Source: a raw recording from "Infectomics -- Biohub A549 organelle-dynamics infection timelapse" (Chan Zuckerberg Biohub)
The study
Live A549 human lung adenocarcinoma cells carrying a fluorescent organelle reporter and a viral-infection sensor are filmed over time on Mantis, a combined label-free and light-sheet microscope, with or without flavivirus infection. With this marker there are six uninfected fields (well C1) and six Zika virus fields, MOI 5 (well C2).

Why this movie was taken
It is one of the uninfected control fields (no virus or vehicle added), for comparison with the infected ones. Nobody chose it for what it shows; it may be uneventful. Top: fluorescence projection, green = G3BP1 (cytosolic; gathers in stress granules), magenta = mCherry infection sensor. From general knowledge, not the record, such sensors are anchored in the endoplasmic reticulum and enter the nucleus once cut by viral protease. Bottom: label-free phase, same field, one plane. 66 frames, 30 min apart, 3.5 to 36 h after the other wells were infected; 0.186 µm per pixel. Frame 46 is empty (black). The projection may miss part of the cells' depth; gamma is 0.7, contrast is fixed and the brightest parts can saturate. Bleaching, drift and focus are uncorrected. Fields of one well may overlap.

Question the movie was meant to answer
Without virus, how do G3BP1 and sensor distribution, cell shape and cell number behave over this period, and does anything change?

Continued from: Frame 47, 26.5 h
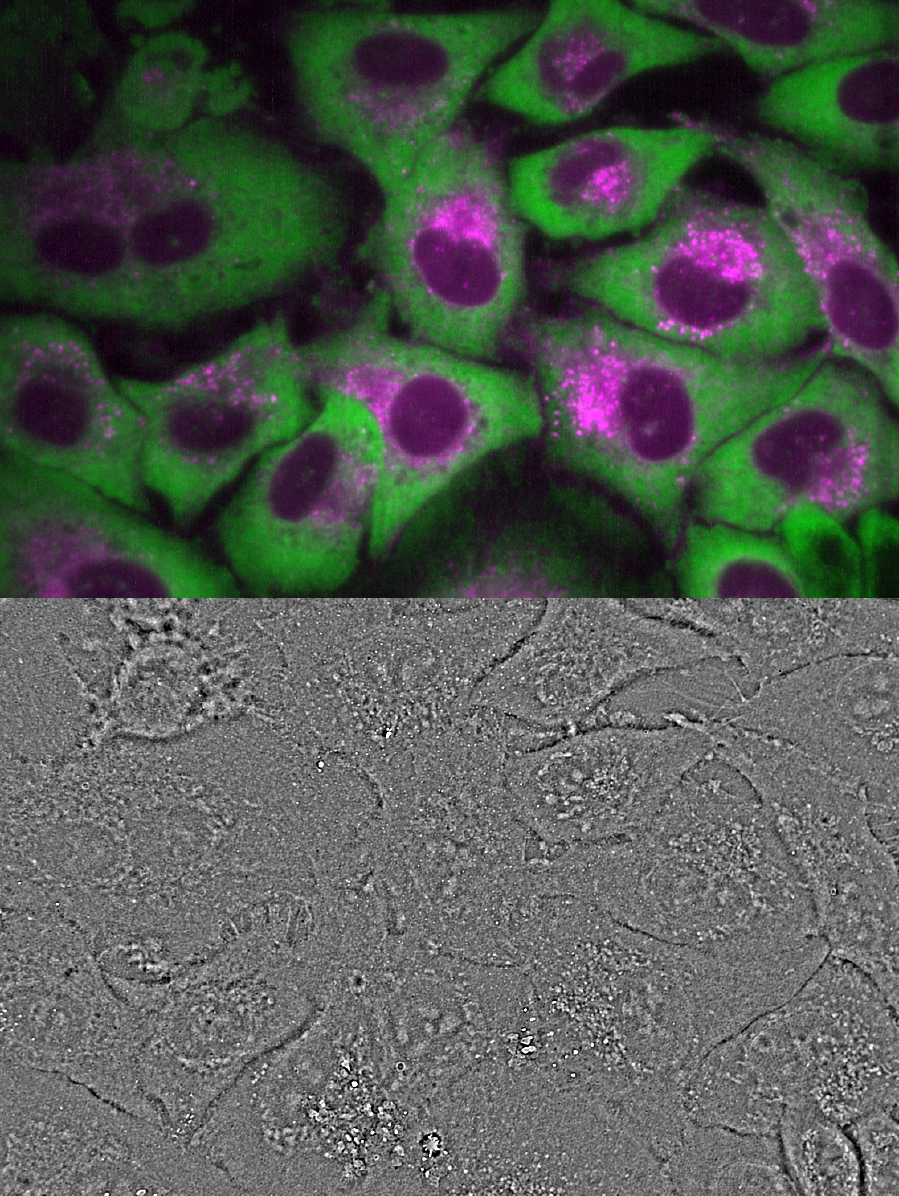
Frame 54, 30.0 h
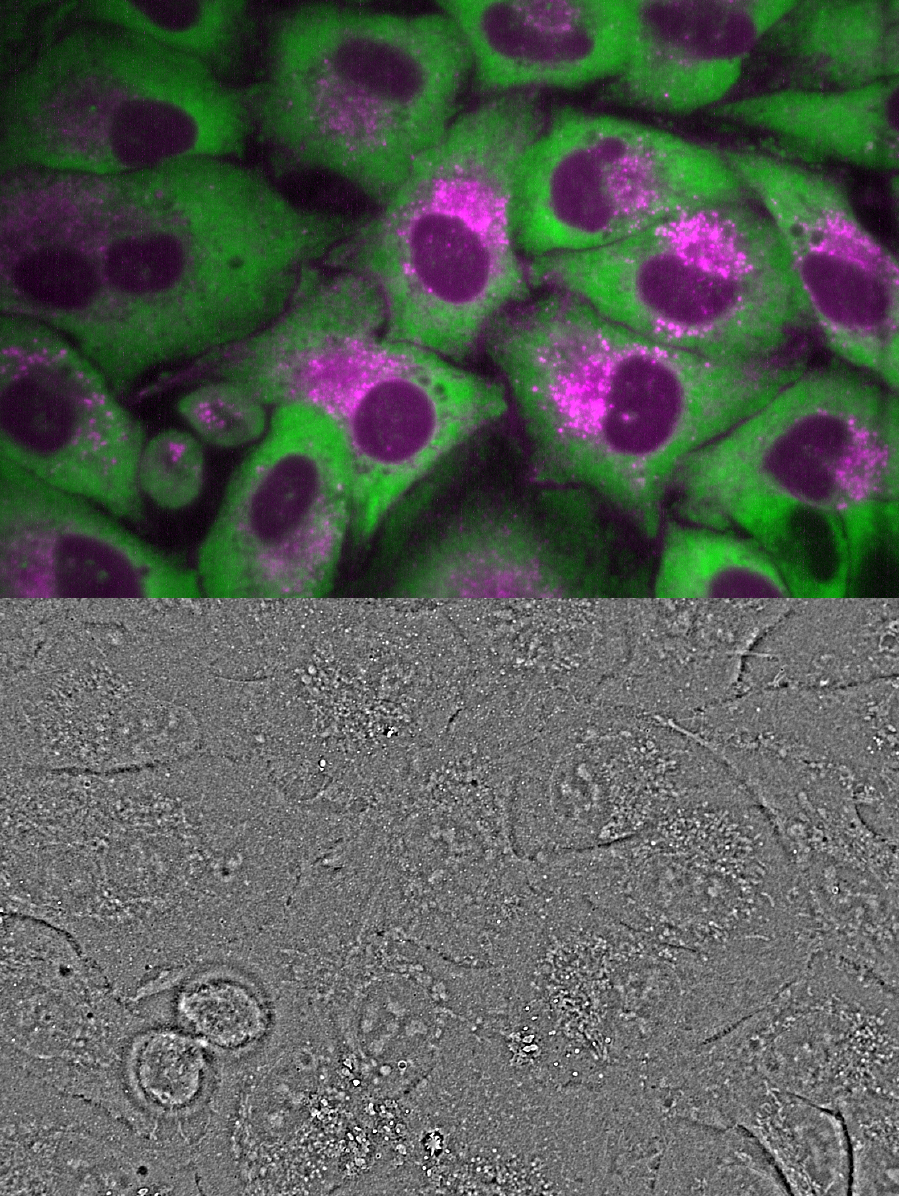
The slender lower-left cell has divided, its daughters probably finishing cytokinesis. At 29.0 h it had drawn in but kept a G3BP1-excluding nucleus; by 29.5 h it was a smooth oval of about 14 by 23 µm without one, and by 30.0 h it was two rounded bodies still touching along that long axis, each with sensor puncta. The fast passage through mitosis matches earlier divisions.

The ragged upper-left cell is alive: it showed a nucleus and flattened by 27.0 h, then spread broadly. This rules out death and favours a post-mitotic daughter, with its sister perhaps beyond the field edge.

The seventh division's daughters have spread, narrowing the gap between them. The lower one's nucleus curves around its puncta and carries a small round lobe, or possibly a micronucleus. The sixth division's upper daughter has lost its notch again, so that indentation is reversible, while its sister pushes a thin lamella up and left.

G3BP1 stays granule-free, and interphase nuclear mCherry shows no clear rise.

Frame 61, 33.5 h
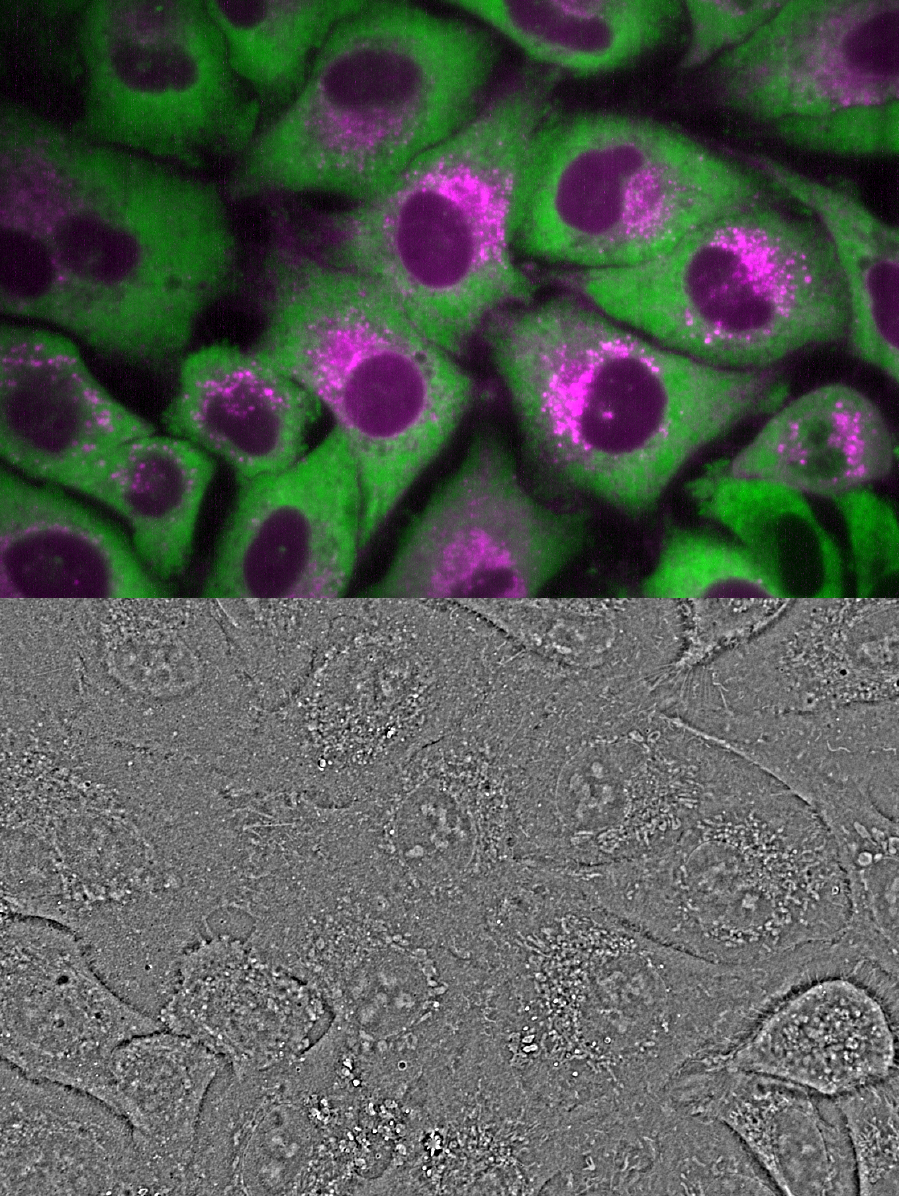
The right-hand cell has entered mitosis, while the slender cell's daughters spread back into G1. The right-hand cell still had an intact nucleus with puncta on one side at 33.0 h. By 33.5 h it had drawn into a thick oval with fine fibres at its edge, and G3BP1 fills much of its former nuclear region around dark patches, probably condensed chromosomes in prometaphase or metaphase. Puncta now flank both sides, but had not encircled the nucleus beforehand, further weakening that link.

The slender cell's daughters regained nuclei by 30.5 h, confirming division. The lower one flattened first; the upper stayed thick until about 31.5 h, then spread with a ragged margin.

The large, dim bottom cell has probably divided as well. At 33.0 h it was a thick, smooth-edged dome over radiating fibres, with G3BP1 among its banded puncta and no nucleus in view; by 33.5 h it extends upward again with a nucleus beneath its puncta. Rounding and re-spreading that fast match the divisions seen here, with a sister off-field. A brief contraction remains possible, because the edge cuts the cell.

The seventh division's lobe now looks continuous with its nucleus, arguing against a micronucleus. G3BP1 stays granule-free, and interphase nuclear mCherry shows no clear rise.

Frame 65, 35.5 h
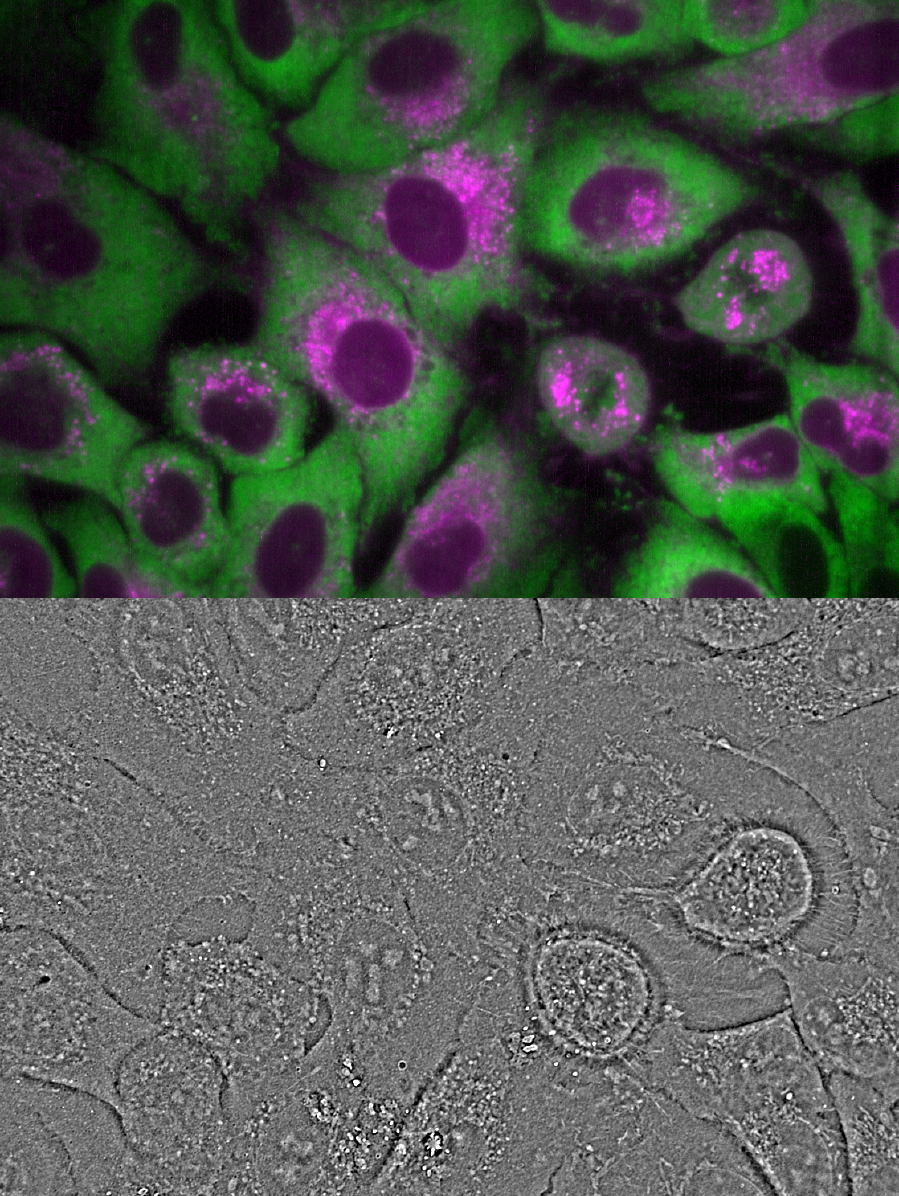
Two neighbouring cells have entered mitosis within the same half-hour, and the right-hand mitosis has finished. At 35.0 h both still had spread bodies and nuclear outlines; by 35.5 h they are bodies about 20–24 µm across, ringed by retraction fibres. G3BP1 now surrounds small dark chromosome zones with sensor puncta on opposite sides, so both are probably in prometaphase or metaphase. In each, puncta spread around the nucleus by 35.0 h, reviving the link to division that the last two mitoses weakened. G3BP1 specks left in the gap are probably cytoplasm on retraction fibres, not stress granules.

The right-hand cell's two ragged daughters had nuclei by 34.0 h, then flattened. The right daughter's nucleus has become lobed around its puncta, showing again that lobing can follow division. A top-edge cell rounded at 34.0 h and re-spread by 35.0 h, possibly another division.

G3BP1 stays granule-free inside cells, and interphase nuclear mCherry shows no clear rise.

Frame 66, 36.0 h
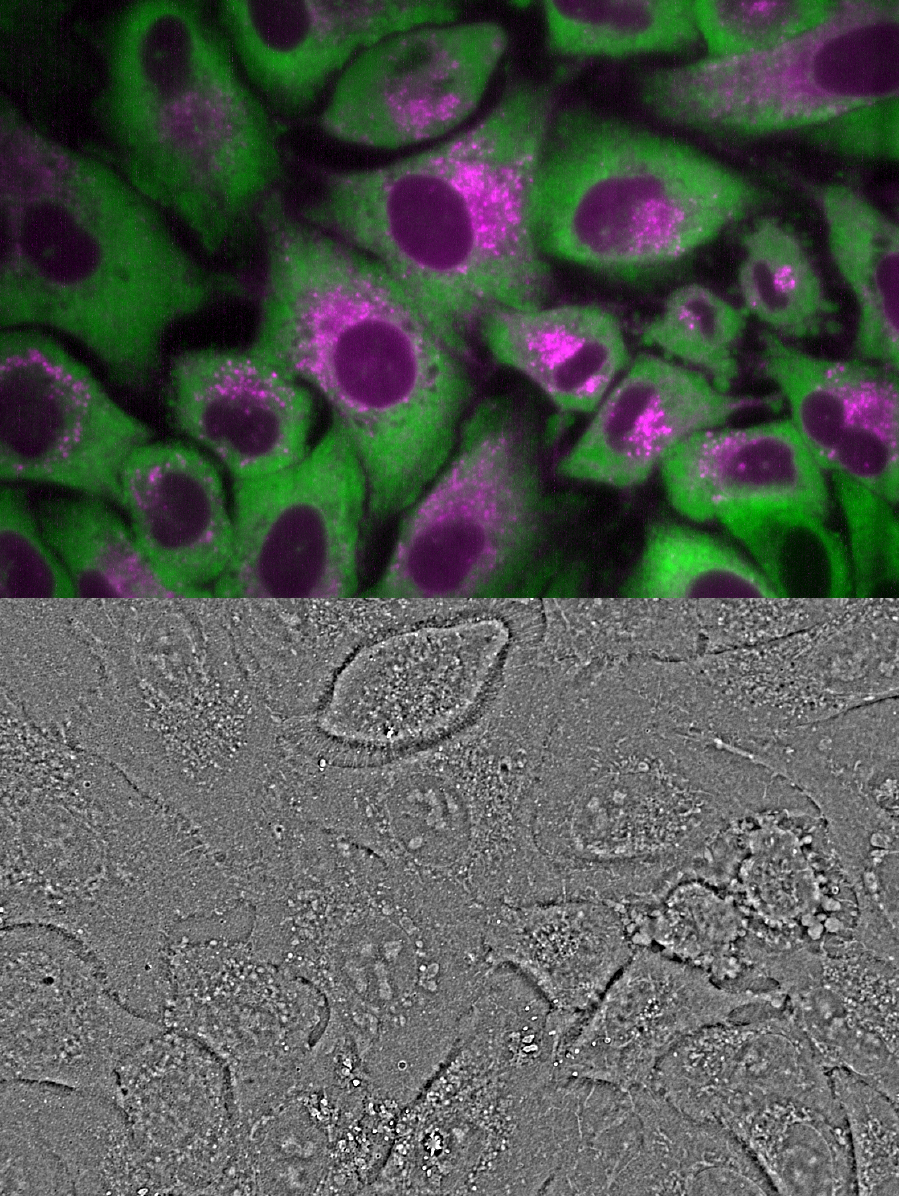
Both mitotic cells have divided, and the G3BP1-bright cell above has just entered mitosis. The lower pair is further along: its daughters have flattened into angular shapes with G3BP1-excluding nuclei and large juxtanuclear puncta clusters. The upper pair is still small, with ragged, blebbed margins in phase and narrow nuclei. These probably mark recent cytokinesis and early re-spreading, since earlier daughters looked similarly ragged, and re-formed nuclei argue against death. Its daughters separated along the axis of the two puncta groups, and the unequal groups seen before division apparently left one daughter with fewer puncta, though projection depth could exaggerate this.

The G3BP1-bright cell contracted into a thick lens about 34 by 16 µm, fringed by retraction fibres. G3BP1 now surrounds a small dark patch, suggesting prometaphase; its puncta had stayed beneath the nucleus, so encirclement is not required for division.

As filming ends, cells still proliferate. G3BP1 stays granule-free and interphase nuclear mCherry shows no clear rise, so in this uninfected field neither readout shows a lasting change.

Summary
These uninfected A549 cells form a loose, motile sheet that fills its gaps by migration, spreading and division. G3BP1 stays smooth in the cytoplasm and outside interphase nuclei in nearly all cells, which suggests no broad block in translation. The brightest sensor mCherry lies in juxtanuclear puncta, probably lysosomal accumulation, over a dim ER-like network and nuclear rim; nuclei keep a faint baseline that one sensor-free cell lacks.

Five cells divided between about 6.5 and 12 h. No further mitosis was seen inside the field until 22 h, while cells mainly traded territory and closed the right-hand gap, though an edge cell may have divided near 18 h. Divisions followed at 22, about 26 (two cells), 29.5, 33.5 and 35.5 h (two neighbours), with probable or possible ones cut off by the edges near 26, 33 and 34 h, and another cell was entering mitosis at 36.0 h. Each dividing cell drew in over retraction fibres, let G3BP1 into the former nuclear space, and usually formed daughters with G3BP1-excluding nuclei within 30–60 minutes. Puncta usually passed to both daughters. Ragged cells that could have been dying re-spread with nuclei, so no death was confirmed.

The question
Partly answered. Without virus, G3BP1 stayed dispersed except in one edge cell, where foci separate from sensor puncta appeared at 13.0–13.5 h and were gone by 14.0 h. Nuclear mCherry showed no lasting rise in most interphase cells that could be followed; in one it brightened about 1.7-fold between 5 and 25 h together with the signal around its nucleus, which does not suggest cleavage. In a Zika-infected field several nuclei were already bright by 14 h and some cells held G3BP1 granules by 19 h, so both readouts can respond. Puncta moved, and cell shape changed with migration and mitosis (8.5, 36.0 h). Visible cells rose from roughly 16 to 26, including partial ones. Division contributed, but drift and edge traffic prevent a growth rate. Mean G3BP1 signal fell by about a quarter here but rose in another control field, so bleaching alone does not explain it; thickness, focus or cell replacement could. Small abrupt mCherry shifts near 9.5 and 18.5 h also occur in the background of the other wells and fields examined, so they are imaging steps. One field cannot represent the well.

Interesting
1. One uninfected cell formed and lost G3BP1 foci within about an hour (13.0–14.0 h). A brief stress may have stalled translation, or raised G3BP1 may have tipped it into condensing, as overexpression can (PMC13036192). Confidence is moderate that they are condensates and low about the cause, because the cell is cut by the edge. Staining for eIF2α phosphorylation and poly(A) RNA, with more frequent imaging, would test it.

2. Nuclei often indent beside sensor puncta (26.5, 36.0 h). Some notches reversed, while one post-division nucleus stayed lobed for hours (8.5, 13.0 h). Centrosomal dynein forces or crowded organelles could bend nuclei, whereas missegregation could cause lasting lobes. The association is fairly secure, the cause is not. Centrosome, lamin and histone markers with dynein inhibition would separate these.

3. The binucleate cell stayed undivided until at least 34.5 h, when one nucleus began to leave view, while its neighbours divided. It may be arrested after failed cytokinesis; A549 cells have wild-type p53 (PMC6835885), but other work found no general checkpoint for failed cytokinesis (PMC554097), so a slow cycle is also possible. Confidence is low from one cell. Longer tracking with p21 staining and EdU labelling would test it.

